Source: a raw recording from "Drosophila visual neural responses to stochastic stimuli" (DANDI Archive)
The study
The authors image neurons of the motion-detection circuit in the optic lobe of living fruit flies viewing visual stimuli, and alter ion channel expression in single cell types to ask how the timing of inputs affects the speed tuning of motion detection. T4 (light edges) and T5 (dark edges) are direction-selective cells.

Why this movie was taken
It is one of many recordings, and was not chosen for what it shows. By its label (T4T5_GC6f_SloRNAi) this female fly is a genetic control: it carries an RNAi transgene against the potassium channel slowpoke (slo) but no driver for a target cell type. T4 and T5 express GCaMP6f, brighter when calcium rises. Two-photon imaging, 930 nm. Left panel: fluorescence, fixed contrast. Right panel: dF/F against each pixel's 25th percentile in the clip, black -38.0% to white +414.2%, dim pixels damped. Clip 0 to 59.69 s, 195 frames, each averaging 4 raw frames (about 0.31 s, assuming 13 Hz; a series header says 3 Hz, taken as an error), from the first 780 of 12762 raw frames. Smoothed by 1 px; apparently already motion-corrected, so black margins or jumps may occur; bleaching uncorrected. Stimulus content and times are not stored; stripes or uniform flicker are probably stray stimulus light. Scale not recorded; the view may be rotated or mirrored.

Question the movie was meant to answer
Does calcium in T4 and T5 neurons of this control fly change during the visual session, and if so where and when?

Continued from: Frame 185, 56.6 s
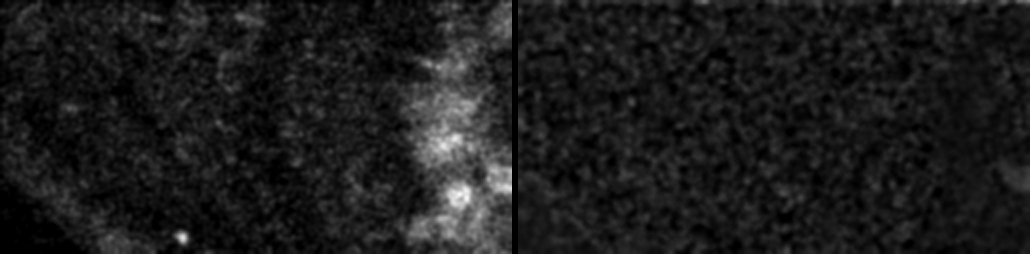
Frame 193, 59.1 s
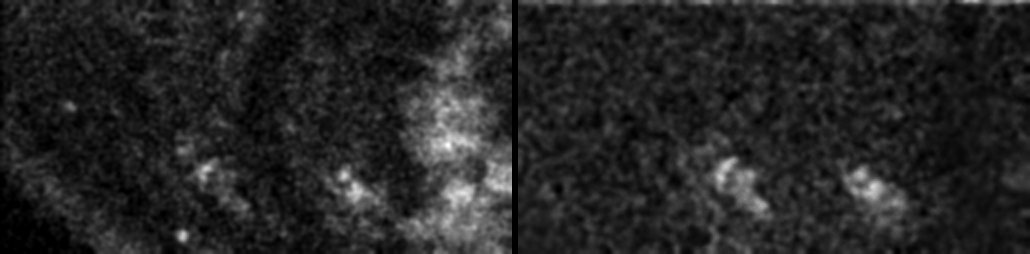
T4 and T5 neurons start a fifth response, and both neurite bands take part at nearly equal strength. GCaMP6f is flat at 58.2 s. It rises at 58.5 s in a small group beside the lumpy zone and more faintly in the other band. By 58.8 s it is raised in two oblique groups of neurites facing each other across the darker strip, and by 59.1 s these have become lobed clusters of swellings. Newly active neurites lie farther from the side holding the compact tissue-edge spot, while the rear of each group dims. This advance runs opposite to the third and fourth waves and along the first wave's track, through almost the same neurites.

The background light has been climbing since about 56.6 s, so this is probably a light edge again, moving as in the first wave, with T4 the likelier source. Matched timing and movement further support retinotopic maps of the same visual space in two layers or neuropils. Onset 12-13 s after the fourth response again suggests repeated stimuli.

The rounded lump has blurred, while the field-margin lump stays about a third above its earlier level. Neither follows the wave, so a focus change remains the likelier cause.

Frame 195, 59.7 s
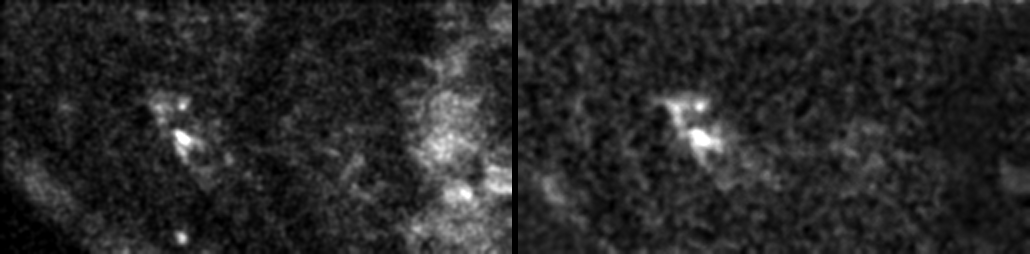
T4 and T5 neurons in the band farther from the lumpy zone now carry nearly all of the fifth response, and calcium is still advancing away from the compact tissue-edge spot. By 59.4 s GCaMP6f exceeds the map's ceiling in neurites ahead of the 59.1 s group. By 59.7 s that core persists while a branch and a separate swelling light up beyond it, and the rear has faded to haze. The active branches at 59.4 and 59.7 s closely match those at 11.4 and 11.7 s, exactly 48 s earlier, so the same neurites are probably replaying the first wave step for step while the background light climbs again.

The other band shrinks to two small swellings, then a faint haze slightly farther along. It also faded at this stage of the first wave, so the shift in balance is reproducible. That favours which neurites this plane happens to sample, or weaker drive at this position, over chance movement.

At 59.7 s a lump sharpens and the tissue edge brightens, probably through slight tissue movement. The clip ends mid-response, so its clearance is unseen.

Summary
T4 and T5 neurons each compare differently timed inputs from neighbouring points in visual space. Preferred motion opens calcium channels in their neurites, and GCaMP6f brightens. In this control fly they sat near their calcium floor most of the time and responded five times, starting at about 10.5, 22.5, 33.5, 45.8 and 58.5 s. Activity ran along two neurite bands separated by a darker strip, usually passing between neighbouring neurites in steps of about 0.3 s, as expected when an edge crosses retinotopic columns. Waves one, two and five travelled away from the side holding the compact tissue-edge spot, and waves three and four toward it. The first response, the fullest seen complete, lasted about 2.7 s. Each complete response cleared within about 0.3-0.9 s of its last clear activity, with no plateau or rebound, which suggests that drive stopped or the active columns left the view, leaving extrusion and indicator decay; the fifth is cut off by the clip's end. The bright lumps, probably cell bodies, stayed nearly flat, except for a rise of about a third in one lump at 12.6-12.9 s, weaker rises at 33.8-34.5 s, and changes in a lump at the field margin after 45 s.

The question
Yes, calcium changes, and the clear responses are in neurites, nearly all in the two bands. They occur at 10.5-13.2, 22.5-24.9, 33.5-36.0, 45.8-47.4 and 58.5-59.7 s. The background light, probably stray light from the screen, gives a clue to why: it climbs at about 8-12, 32-38 and from 56 s, falls at 21-26 and 44-50 s, and every response falls within one of these ramps. Two flies from the same dataset show nearly the same background time course, so it follows the stimulus programme. The first, third and fifth waves therefore probably answer light edges and are mostly T4; the second and fourth probably answer dark edges and are mostly T5. The neurons stay silent under steady bright or dark light. This is indirect: stimulus content is not stored, and the label cannot separate T4 from T5. The movie also cannot identify neuropil layers or show what slo knockdown changes. Small tissue or focus shifts probably explain the changes at 20.9 s and at the tissue edge at 59.7 s, and possibly the margin lump.

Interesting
First, what look like the same neurites respond at 11.4-11.7 and 59.4-59.7 s, in closely matching patterns exactly 48 s apart. The sequence of light edge and dark edge one way, light edge and dark edge back, then light edge the first way again suggests a repeating cycle of about 48 s. I am confident of the match, fairly confident of the cause; stimulus logs would test it.

Second, in the band farther from the lumpy zone the track follows direction, not light or dark. The second and fifth waves mostly retrace the first, and most of the fourth lies on the third, in a strip nearer the darker gap. In other work, T4 and T5 axons of one preferred direction share a lobula plate layer, and layers 1 and 2, or 3 and 4, prefer opposite directions (PMC5582866), so these tracks may be adjacent layers. This is a guess, and part of the band beside the lumpy zone responds to both directions; layer markers and edges in four known directions would test it.

Third, the two waves tied to falling light are much weaker than the three tied to rising light, and a thin process on the tissue-edge side lights only at 22.5 s, in the first of them. T5 may be less well driven or less well sampled here, and that process could be an axon or a T5 dendrite in the lobula. T4-only or T5-only expression and volumetric imaging would separate these.

